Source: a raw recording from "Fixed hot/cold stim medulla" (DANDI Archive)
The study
The authors image live larval zebrafish by two-photon microscopy while the water flowing past is warmed and cooled, to ask how neurons of the medulla represent hot and cold. Planes through the hindbrain were recorded one after another, each during its own run of the same roughly 18 min temperature sequence.

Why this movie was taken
It is one plane (index 5) of many from fish 85 (6 days post fertilisation, nac -/-; Elavl3-H2B:GCaMP6s), not chosen for what it shows. Each small spot is a neuronal nucleus, brighter when its neuron is active. One grey panel, 0-1068 s, 171 frames, each a 6.3 s average of 15 raw frames, so faster changes are blurred. Pixels 0.893 µm; field about 400 µm; orientation may be rotated or mirrored. Smoothed, fixed contrast, no motion or bleaching correction; speckle is noise and focus can drift. The field can include regions beyond the medulla. Approximate water temperature: 24.7 °C at start; 18.6 by 78 s; 25.1 by 104 s; 30.3 by 159 s; 28.7 by 196 s; 34.0 by 224 s; about 32.3 at 252-320 s; about 18 at 412-496 s; 25.1 at 544-628 s; about 32 at 664-733 s; 25.4 by 807 s; 18 at 923-971 s; about 29 at 1008-1024 s; 25.2 by 1051 s; 29.8 at end.

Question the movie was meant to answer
Does the brightness of nuclei in this plane change with water temperature, and if so where and when?

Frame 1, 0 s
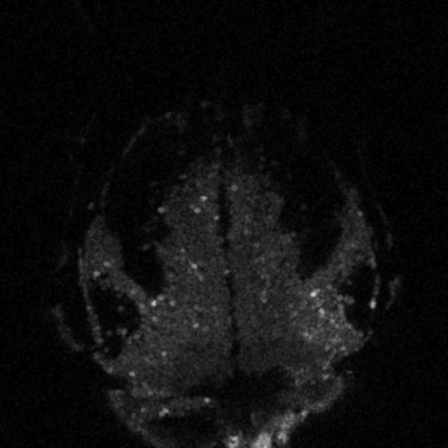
The system is the hindbrain of a 6-day-old zebrafish larva that is about to have its surroundings warmed and cooled. The elavl3 promoter puts GCaMP6s in most neurons, and H2B holds it in the nucleus. When a neuron fires, calcium enters the cell and spreads into the nucleus, so nuclear brightness is a slow, smoothed report of spiking. In earlier zebrafish work, trigeminal sensory neurons carried heat signals from the head into the hindbrain, and whole-brain imaging with this indicator found hindbrain neurons that follow the rate of heating and others excited by cold (PMC10310322). This sequence asks which nuclei here respond to warming, cooling or both.

Packed neuronal somata flank a narrow dark midline, probably the ventricle or a cell-poor seam. They narrow toward one end, as the medulla does toward the spinal cord, and end at the broad end at a dark gap with a band of tissue beyond it, probably the fourth ventricle and cerebellum. I therefore take the narrow end as caudal and the broad end as rostral. The dark lateral areas are probably neuropil, where axons and dendrites meet and few nuclei lie.

At 24.7 °C, before the first cooling, most nuclei are dim, with scattered brighter ones and a denser bright group in the rostral lateral tissue of one side. These neurons may be spontaneously active, or may simply contain more indicator; a slight tilt could explain the asymmetry. One frame cannot separate these, so this is only the baseline for comparison.

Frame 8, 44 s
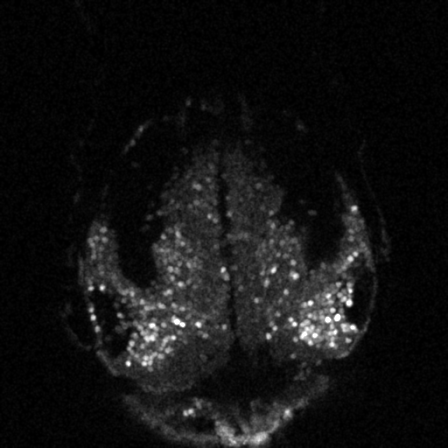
Paired groups of neurons in the rostral lateral hindbrain are being recruited, probably by the cooling that takes the water from 24.7 °C to 18.6 °C by 78 s. A few nuclei in one lateral group are already bright by 25 s, just before the water starts to cool, so some activity there precedes the stimulus. From 31 to 44 s many neighbours join, the opposite group lights up too, and by 44 s bands of neurons on either side of the midline follow, with the water still near 23 °C. Since H2B-GCaMP6s integrates calcium over seconds, this climb suggests sustained firing and growing recruitment.

The tissue nearest the midline stays mostly dim, so activation is selective. The focal plane shifted early, but the outlines are nearly steady from 31 s while nuclei brighten, so drift alone cannot explain it. The lateral group noted at 0 s is now clearly bilateral, though still stronger on one side.

A weaker, brief brightening in the same regions at 13 s faded by 25 s, so spontaneous or movement-related activity remains possible; later coolings will test this.

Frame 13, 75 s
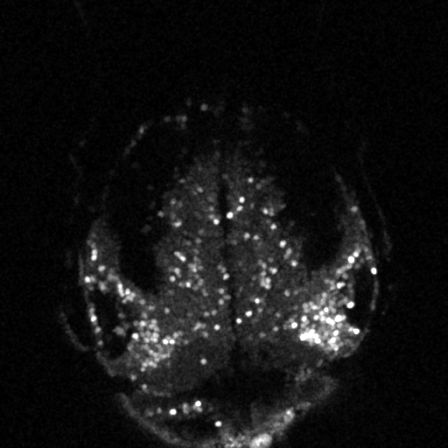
A second, sparser set of neurons is switching on across the medial hindbrain as the water nears its coldest point. The medial bands that lit at 44 s lose most of their added brightness by 50-57 s, so the growing, sustained recruitment I described earlier does not hold for them. Their brief firing could signal falling temperature, but a movement or spontaneous burst fits equally well.

From about 57 s, scattered nuclei on both sides brighten in place and keep climbing to 75 s, including several beside the midline and farther caudally, where the tissue had been quiet. Dim neighbours remain among them, so this is not a general brightening, though slight focal drift may alter a few nuclei. This slow build suggests neurons that integrate cold input or prefer low temperature; rewarming should tell.

Both rostral lateral groups stay active. The stronger one climbs steadily, while the opposite one only dips at about 50 s and then recovers, so both keep firing as the water cools.

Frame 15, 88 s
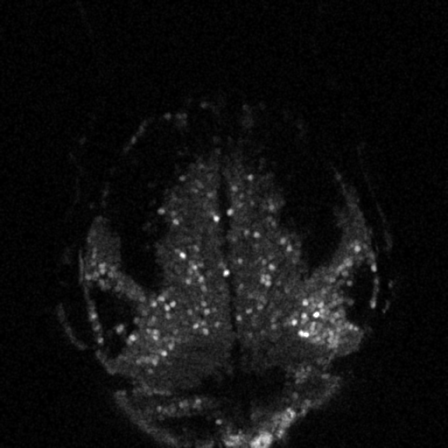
Most of the neurons active near the coldest point are quieting as the water turns from 18.6 °C back toward 25 °C. At 82 s, just after the turn, the medial set has thinned only slightly, chiefly toward the caudal tip; by 88 s many medial nuclei have dimmed on both sides with the tissue almost in register. This fits the cold-preferring or cold-integrating neurons suggested at 75 s, and equally neurons driven by falling temperature. H2B-GCaMP6s clears slowly, so firing probably dropped sharply near the turning point.

Both rostral lateral groups weaken too, leaving the stronger one with a few bright nuclei among dim neighbours. Because lateral and medial sets fall together, a brain-wide change of state, such as the end of a movement bout, could also explain it. A few nuclei beside the midline stay bright, one of them peaking only at 82-88 s, so the decline is uneven.

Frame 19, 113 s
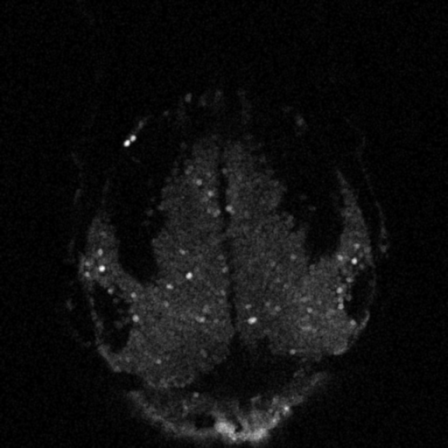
A subset of the rostral lateral neurons fires during rewarming while the scattered medial set stays quiet, so the two populations separate. By 94 s, as the water climbs toward 25 °C, many nuclei in the stronger lateral group brighten sharply among fading neighbours, with a few on the opposite side. They fade through 101 and 107 s as the water reaches about 25 °C. Meanwhile most medial nuclei lose their remaining signal.

This weakens the brain-wide state change I proposed at 88 s, and the lateral decline I described then was only a pause for these cells. They may signal temperature change in either direction, or fire in spontaneous or movement-linked bursts. The medial set still fits cold or cooling drive.

One nucleus near the midline, between the lateral groups, switches on at 101 s, peaks by 107 s, and is a candidate warming response. A pair of cells on the thin caudolateral rim, perhaps outside the brain, also brightens over 94-113 s. By 113 s the tissue outlines have shifted, so the near-complete lateral loss is probably partly focal.

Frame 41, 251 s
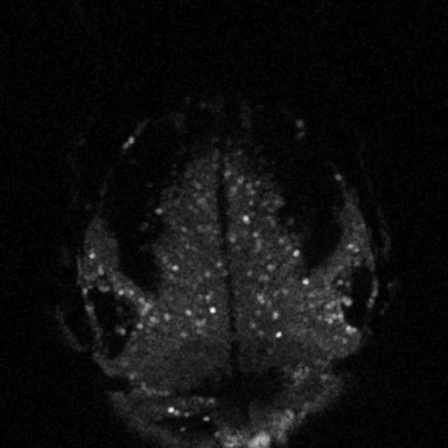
Warming recruits medial neurons in a brief bilateral burst, then a wider set near the hottest point. At 138 s few medial nuclei are active. By 150-157 s, as the water passes 28 °C, sparse medial nuclei brighten in roughly matching positions on both sides, and at 163 s, near 30.5 °C, mirrored clusters bordering the neuropil flash on together with both caudolateral margins. By 169 s most have faded although the water stays near 31 °C, so this burst marks the rise or a heat-evoked arousal more than warmth itself. Scattered medial nuclei stay active at 182-207 s, so a minority may prefer warmth.

From 213 s, toward the 34 °C peak, more caudal medial nuclei light up, as do neurons in the lateral tissue along and just caudal to the lateral cavities. The lateral cores that fired in the cold stay near baseline, so this is a different lateral set. By 251 s these neurons have partly faded at about 32 °C, fitting adaptation or a brief arousal burst.

The plane shifts noticeably at 213 s, exposing new nuclei rostrally, so part of this spread may be focal. I cannot tell whether the earlier cold-active medial cells are among these.

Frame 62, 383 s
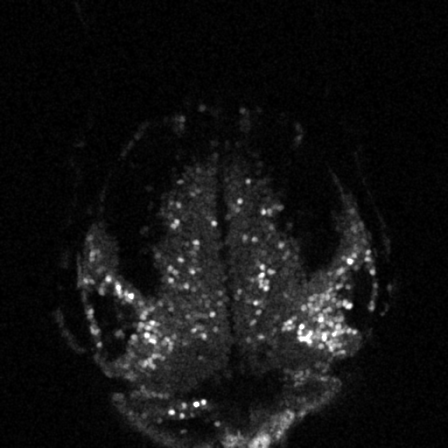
Renewed cooling drives the strongest recruitment so far. While the water holds near 32 °C, both sides brighten modestly at 270-276 s and then mostly fade by 295-314 s. A few nuclei stay bright, among them one at the edge of the lateral neuropil that is bright from about 257 s, so only a minority of neurons here probably signal steady warmth.

Once cooling begins after about 320 s, small medial clusters on both sides switch on within 10-20 s, including a row of three nuclei, and strengthen through 383 s, while several warm-period nuclei fade. The neuropil-edge nucleus switches off by 376 s, as the water passes about 24 °C. The rostral lateral groups are still quiet at 339 s, begin firing by 358-364 s near 26 °C and are intensely active on both sides by 383 s, again more on one side. The outlines change little over these last 19 s, so focus alone cannot explain that surge.

This repeat favours cooling drive over a chance burst. The order differs from the first cooling, when lateral cells led. Perhaps medial cells detect falling temperature even from warmth, while lateral cells need water below about 27 °C; input may also accumulate during this longer ramp.

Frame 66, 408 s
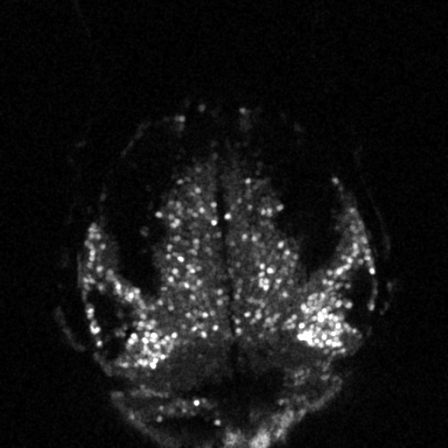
As the water nears 18 °C, the cold response passes from gradual recruitment into a sudden expansion across the whole plane. Between 383 and 402 s the early medial clusters stay active while a few nuclei, including some beside the midline, climb slowly. The weaker rostral lateral group also fills in, narrowing the asymmetry. Then by 408 s, within about one 6 s frame, many more medial neurons brighten on both sides, along with the lateral bands. The tissue is nearly in register from 402 to 408 s, so focus explains little of this jump.

A slow temperature ramp could produce such a step if many neurons share a cold threshold or excite one another, but a struggle or arousal burst could add to it. The recruitment remains selective: the rostral medial zone between the lateral groups stays dim, and a short row of nuclei farther rostrally, across the dark gap and probably cerebellar, mostly fades by 390 s. The coming cold hold should separate neurons tuned to low temperature from those driven by cooling.

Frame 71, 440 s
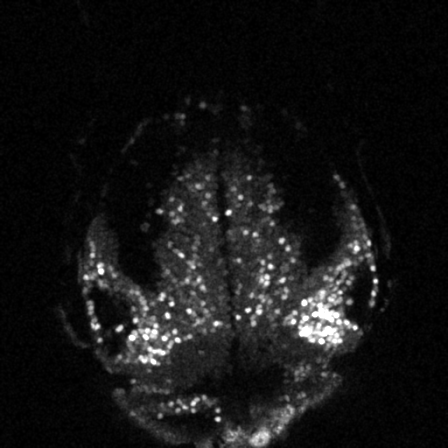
During the first half-minute of the cold hold, the cold response separates into sustained and fading parts. With the water steady near 18 °C, the stronger rostral lateral group stays intensely active from 421 to 440 s, easing only slightly, while the opposite group remains active. Continued firing after cooling stops suggests that these neurons report low temperature itself or hold accumulated input, and so are not driven by falling temperature alone.

Many medial nuclei recruited at 408 s dim gradually, as do the more caudal lateral bands, especially on the weaker side. Those neurons probably respond to cooling or adapt to steady cold. Some medial clusters and nuclei beside the midline persist, so the medial population is mixed.

The short rostral row that had faded by 390 s regains several bright nuclei from 421 s, perhaps as a delayed cold response. The tissue shifts slightly, so individual gains and losses there and medially may be partly focal.

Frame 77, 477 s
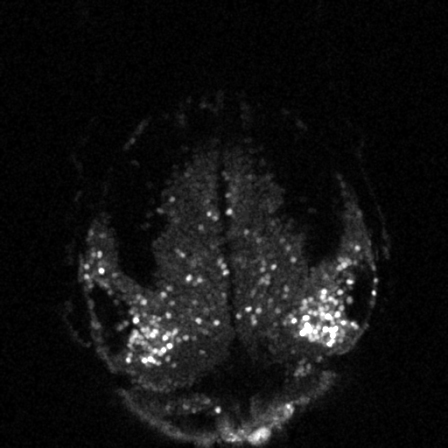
The steady cold now separates the two populations more clearly: most medial neurons fall quiet while both rostral lateral groups keep firing. With the water still near 18 °C, medial nuclei dim progressively from 440 to 477 s, most completely toward the caudal tip, and nuclei along the lateral margins fade too. This decline continues about a minute after cooling ended, longer than H2B-GCaMP6s clearance alone would probably take, so many of these neurons probably adapt gradually and do not simply stop when the temperature stops falling.

The stronger lateral group loses some brightness but remains intensely active, and the weaker one largely holds, supporting a sustained cold signal or persistent arousal.

A few neurons do the opposite: a small pair beside the midline brightens from about 452 s and stays bright, perhaps accumulating cold input. One of the pair lies where a midline nucleus was bright late in the first cooling (75-94 s), so its cold response probably repeats. The rostral row's revival fades by about 459 s, which weakens my delayed-cold suggestion. Slight focal drift may contribute to individual changes.

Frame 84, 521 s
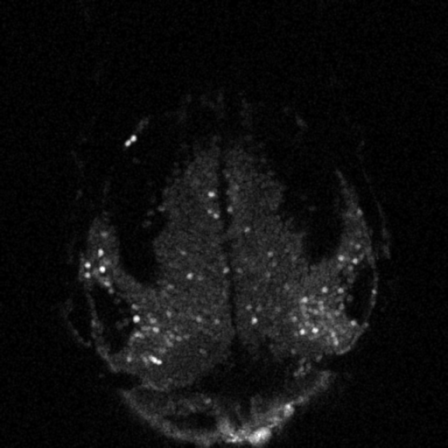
The lateral cold response is shutting down as the water leaves 18 °C and starts back toward 25 °C. Both rostral lateral groups keep firing through 490 s, about 80 s into the cold hold, then weaken together from 503 s and have lost most of their brightness by 521 s, while the water is still only about 22 °C. At that same temperature these groups fired strongly during both earlier coolings (about 50 and 386 s). Because H2B-GCaMP6s clears slowly, lag would leave them too bright on rewarming, not too dim, so firing must fall steeply once temperature turns. The tissue outlines stay in register, so this is not focus. Low temperature probably sustains these neurons, while the direction of change gates them; sustained firing that ends on rewarming also argues against persistent arousal. Unlike at 94 s, neither group bursts again on rewarming so far.

The remaining medial nuclei, including those beside the midline, fade over the same period, so they too were probably cold-driven.

A few cells do the opposite. A caudal nucleus beside the midline is bright from 503 s, the nucleus between the lateral groups that flashed at 101-113 s brightens modestly again, and the caudolateral rim pair, perhaps outside the brain, brightens to 521 s. The last two repeat their response to the first rewarming, making them candidate warming responses. A small pair within the weaker lateral group stays bright.

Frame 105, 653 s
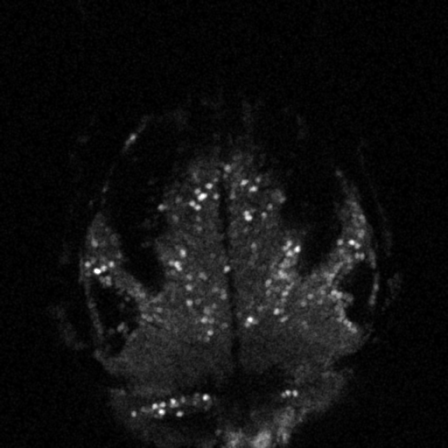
Warming now recruits a different set of neurons from the cold hold. Both rostral lateral groups finish shutting down by 540 s, and through the hold near 25 °C only scattered nuclei flicker. The plane moves to a neighbouring depth during this hold, so it cannot be compared cell by cell with the cold period; a separate run at the adjacent depth, where the lateral tissue also fires in the cold, is likewise quiet here, which supports a real silence.

As warming starts, mirrored medial clusters flash at 634 s, largely fade by 640 s, and flash again at 653 s near 30 °C, now including many nuclei toward the caudal tip. Such repeated short bursts suggest that these neurons mark rising temperature or join heat-evoked arousal. The rostral lateral tissue stays dim, which supports cold tuning there.

Nuclei at the more caudal lateral margins, bright at 521-540 s and quiet by 565 s, are active again, so some may signal warming itself. The rim pair, quiet by 560 s, returns strongly at 640 s, its clearest response yet, which makes it a better warming candidate.

The rostral row is strongly lit at 653 s, so my delayed-cold reading was probably wrong. The plane jumps again just before 653 s, however, so new nuclei may be in view.

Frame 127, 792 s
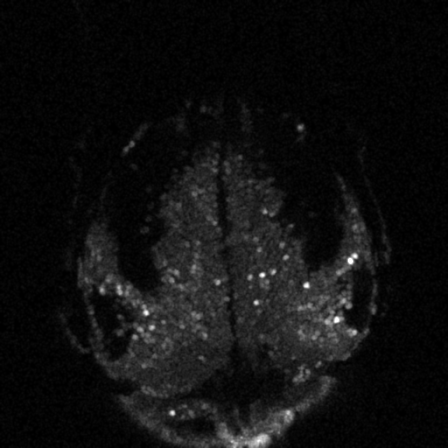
The warming response ends early, and renewed cooling then begins recruiting other neurons. The mirrored medial clusters bright at 653 s are much weaker one frame later, at 659 s, with the tissue nearly in register and the water still climbing to 32 °C, so this was a brief burst at a point in the rise and not a report of warmth. Only scattered medial nuclei stay active through the hold. The rostral row also fades by 697 s, and only a few of its nuclei return.

One nucleus at the edge of the lateral neuropil does the opposite: it climbs from about 703 s, late in the warm hold, is intensely bright by 728 s, before cooling starts, and stays so to 792 s. It lies where a nucleus behaved the same way in the previous warm hold, so it probably reports sustained warmth.

As cooling starts, the row of three medial nuclei that lit in the previous cooling returns by 760 s and strengthens. By 792 s, near 27 °C, the stronger rostral lateral group brightens modestly, with a few nuclei opposite. This repeats the medial-before-lateral order of the previous cooling from warmth, and nearly the same onset temperature. Firing near 27 °C while cooling, yet so little at 22 °C while rewarming, again suggests that falling temperature or preceding warmth contributes.

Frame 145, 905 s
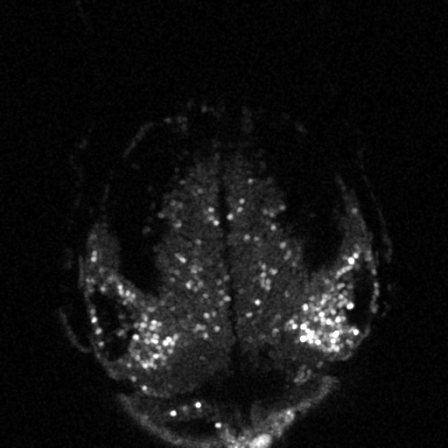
The cold response returns in its clearest form: rostral lateral neurons lead and scattered medial neurons follow. The lateral brightening seen at 792 s peaks near 804-810 s and eases only partly, and the stronger group stays weakly active through 829-866 s while the water drifts near 24-25 °C, so mild cooling holds some of these neurons on. The three early medial nuclei fade, and the neuropil-edge nucleus switches off by 816 s. Both lateral groups then surge by 886 s and intensify by 905 s, as the water heads to 18 °C. Many medial nuclei, including caudal ones beside the midline, join mainly between 886 and 905 s. The tissue stays nearly in register, so focus explains little.

As in the first cooling, which also started near 25 °C, lateral neurons lead; in both coolings from about 32 °C, a few medial cells came first. The starting temperature therefore seems to set the order. Probably lateral neurons need only modest cooling, most medial neurons need colder water, and the early medial cells respond to the fall from warmth. The rostral medial zone stays dim, so recruitment remains selective, though arousal may still add to it.

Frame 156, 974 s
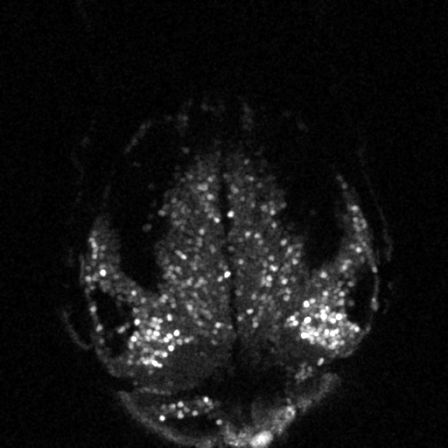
The cold response again splits into fading and sustained parts during this second hold at 18 °C, and a new, broader activation begins as the hold ends. Medial recruitment continues to about 930 s, just after the water reaches 18 °C, then some of those nuclei dim by 961 s. The band of neurons caudal to the stronger lateral group fades too, while both rostral lateral cores keep firing to 974 s. This repeats the previous hold, supporting a sustained cold signal laterally and adaptation or cooling drive medially.

A nucleus beside the midline switches on at 930-936 s, within about 15 s of reaching 18 °C, and stays bright. It occupies the position of one of the pair that lit at 452 s and of a nucleus bright late in the first cooling, so probably the same neuron responds in all three coolings. Its delay in the cold varies, from over 30 s last time to about 10 s now.

Between 961 and 974 s, many additional medial and caudolateral marginal nuclei brighten modestly on both sides, with little tissue shift. This could be the earliest response to warming, or arousal; the coming rise should help tell. The rostral row fades and returns within the hold, so its activity does not simply follow temperature.

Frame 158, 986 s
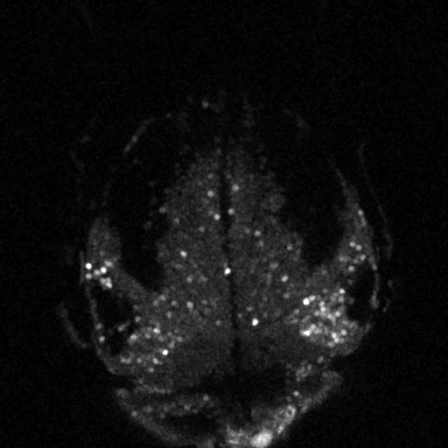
Rewarming is shutting down the cold response across both populations while a few neurons switch on. As the water leaves 18 °C, most medial nuclei dim by 980 s and are faint by 986 s. Both rostral lateral groups weaken too, the weaker one to scattered nuclei while the stronger keeps a bright core. Because H2B-GCaMP6s clears slowly, firing probably fell steeply at the turn. This repeats the second rewarming and supports cold drive. The broad medial brightening at 974 s therefore now looks like a brief burst, not the start of a warming response.

Against this decline, a cluster at one caudolateral margin brightens by 986 s. Marginal nuclei were also active during the last rewarming, so some probably signal rising temperature. The nucleus near the midline between the lateral groups climbs through both steps. It sits where a nucleus fired in the first two rewarmings, so it is a reproducible warming candidate. The long-lit midline nucleus stays bright.

The tissue stays nearly in register, so focus explains little of these changes.

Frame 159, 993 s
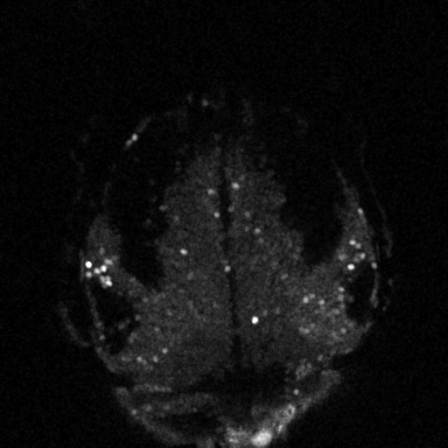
Rewarming now silences almost the whole cold-driven population, leaving a small set of neurons that fire during the rise. Within one 6 s frame the stronger rostral lateral group loses the bright core it still had at 986 s, and only a few faint nuclei remain in the weaker one. So steep a drop with a slow nuclear indicator suggests that these neurons nearly stopped firing, perhaps through active inhibition by warming as well as loss of cold input. The long-lit midline nucleus also dims, which supports cold drive. The tissue is nearly in register and other nuclei stay sharp, so focus alone is unlikely.

The caudolateral marginal cluster stays bright, and nuclei at the opposite margin stay active, making this candidate warming response bilateral. The pair of cells on the thin caudolateral rim, perhaps outside the brain, also switches on, as it has during the earlier rewarmings and warmings, so it is one of the more consistent warming responders here. The nucleus near the midline between the lateral groups stays intensely bright.

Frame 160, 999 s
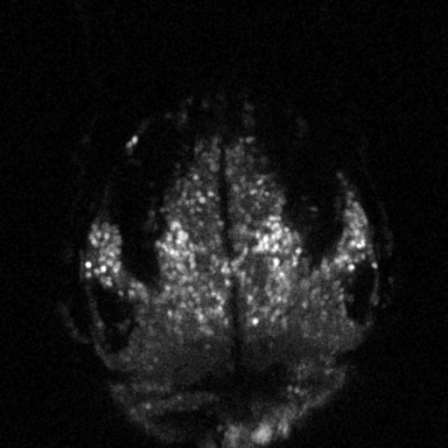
Rapid warming now sets off a massive, bilateral activation that spares the rostral lateral groups. Within one 6 s frame, as the water climbs from 18 toward 29 °C, well over a hundred more nuclei brighten. They are densest in mirrored medial clusters bordering the neuropil and in both caudolateral margins, with many more spread toward the midline. My picture at 993 s of only a small set firing during the rise was therefore premature.

So fast a rise in a slow nuclear indicator points to strong, synchronous firing. The same regions flashed more weakly in earlier warmings (163, 634 and 653 s), and a separate run at the adjacent depth also shows its largest surge at this point of the ramp, so chance is unlikely. Shared warming input, perhaps with recurrent excitation or rebound from cold, could cause it, but a heat-evoked struggle or arousal burst fits equally well. The pattern is selective: the rostral medial zone stays dim, and the cold-driven lateral nuclei remain faint or dim further, again separating them from warming neurons.

The nucleus between the lateral groups and the brightest marginal nuclei stay in place, so focus cannot explain the surge, though a plane shift may alter individual cells.

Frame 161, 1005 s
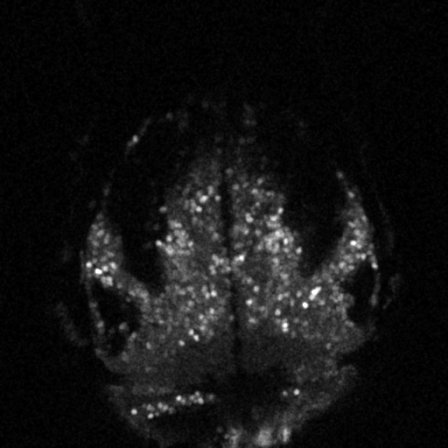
The mirrored medial clusters and both caudolateral margins stay active as the water nears 29 °C, so the warming response has outlasted its sudden onset. It looks sparser, and many nuclei between the clusters and the midline are dimmer. Some neurons may have fired only a brief burst, but losing so many signals within 6 s is fast for H2B-GCaMP6s.

The plane has clearly moved: tissue at the caudal tip drops out, the bright nucleus between the lateral groups is no longer recognisable, and the rostral row sharpens from a diffuse band into distinct nuclei. A heat-evoked struggle or thermal expansion of the preparation could cause this, since the plane also shifted during earlier warmings, near 213 and 653 s.

A few intensely bright nuclei in the lateral tissue of one side may therefore be newly in view, not newly recruited. The row's strong signal at 653 s was probably partly focal too, so it is weak evidence for warm tuning.

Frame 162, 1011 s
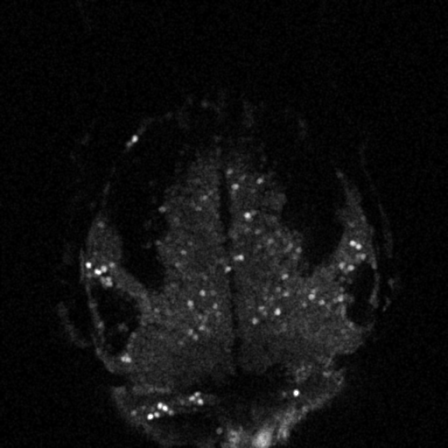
The broad warming response collapses as the temperature stops climbing, leaving sparse neurons active. Within one 6 s frame, with the water now near 29 °C, both mirrored medial clusters and most of each caudolateral margin fall to near background. This corrects my 1005 s suggestion of a lasting response: most of these neurons fired only transiently, so they probably signal rapid warming or took part in a heat-evoked arousal burst, and do not report warmth itself. The bursts at 163 and 653 s were equally brief, which supports this.

A minority persists: a few nuclei at both margins, isolated medial ones and a pair beside the midline. These may encode steady warmth, or may clear calcium more slowly.

Several of these nuclei and the rim pair keep their positions, so sideways movement cannot explain the loss. It is steep for H2B-GCaMP6s, however, and the rostral tissue changes shape, so a small change in depth probably exaggerates it and makes newly bright nuclei at the rostral lateral edge doubtful.

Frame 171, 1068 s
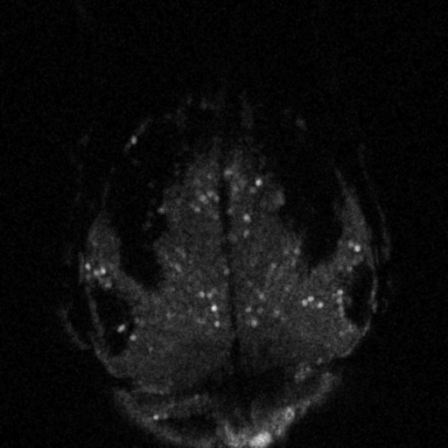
The warming-linked neurons fall quiet as the water cools from 29 to about 25 °C, and only a few are active again when it reaches 29.8 °C. Most caudolateral marginal nuclei and the rim pair dim by 1030 s and partly return by 1068 s, alongside a bright trio in the lateral tissue of one side. The plane shifts away and then nearly returns over the same period, so temperature-linked movement could produce part of this apparent tuning.

No bilateral surge like that at 999 s appears in this plane by its last frame, though the recording stops just as this rise of about 5 °C ends. In separate runs at other depths of the same fish, medial neurons do brighten at this final rise, so the absence here is weak evidence against a warming signal; a larger rise, rebound from cold, or arousal may have enlarged the 999 s surge. Neither rostral lateral group fires strongly, although the water cooled to 25 °C, consistent with needing colder water.

A caudal nucleus stays recognisable through cooling and warming, so it probably does not track temperature. The rostral row remains mostly dim although its plane is nearly restored, again arguing against warm tuning. Cells bordering one lateral cavity, whose identity is uncertain, flash near 1043 s, but may be newly in focus.

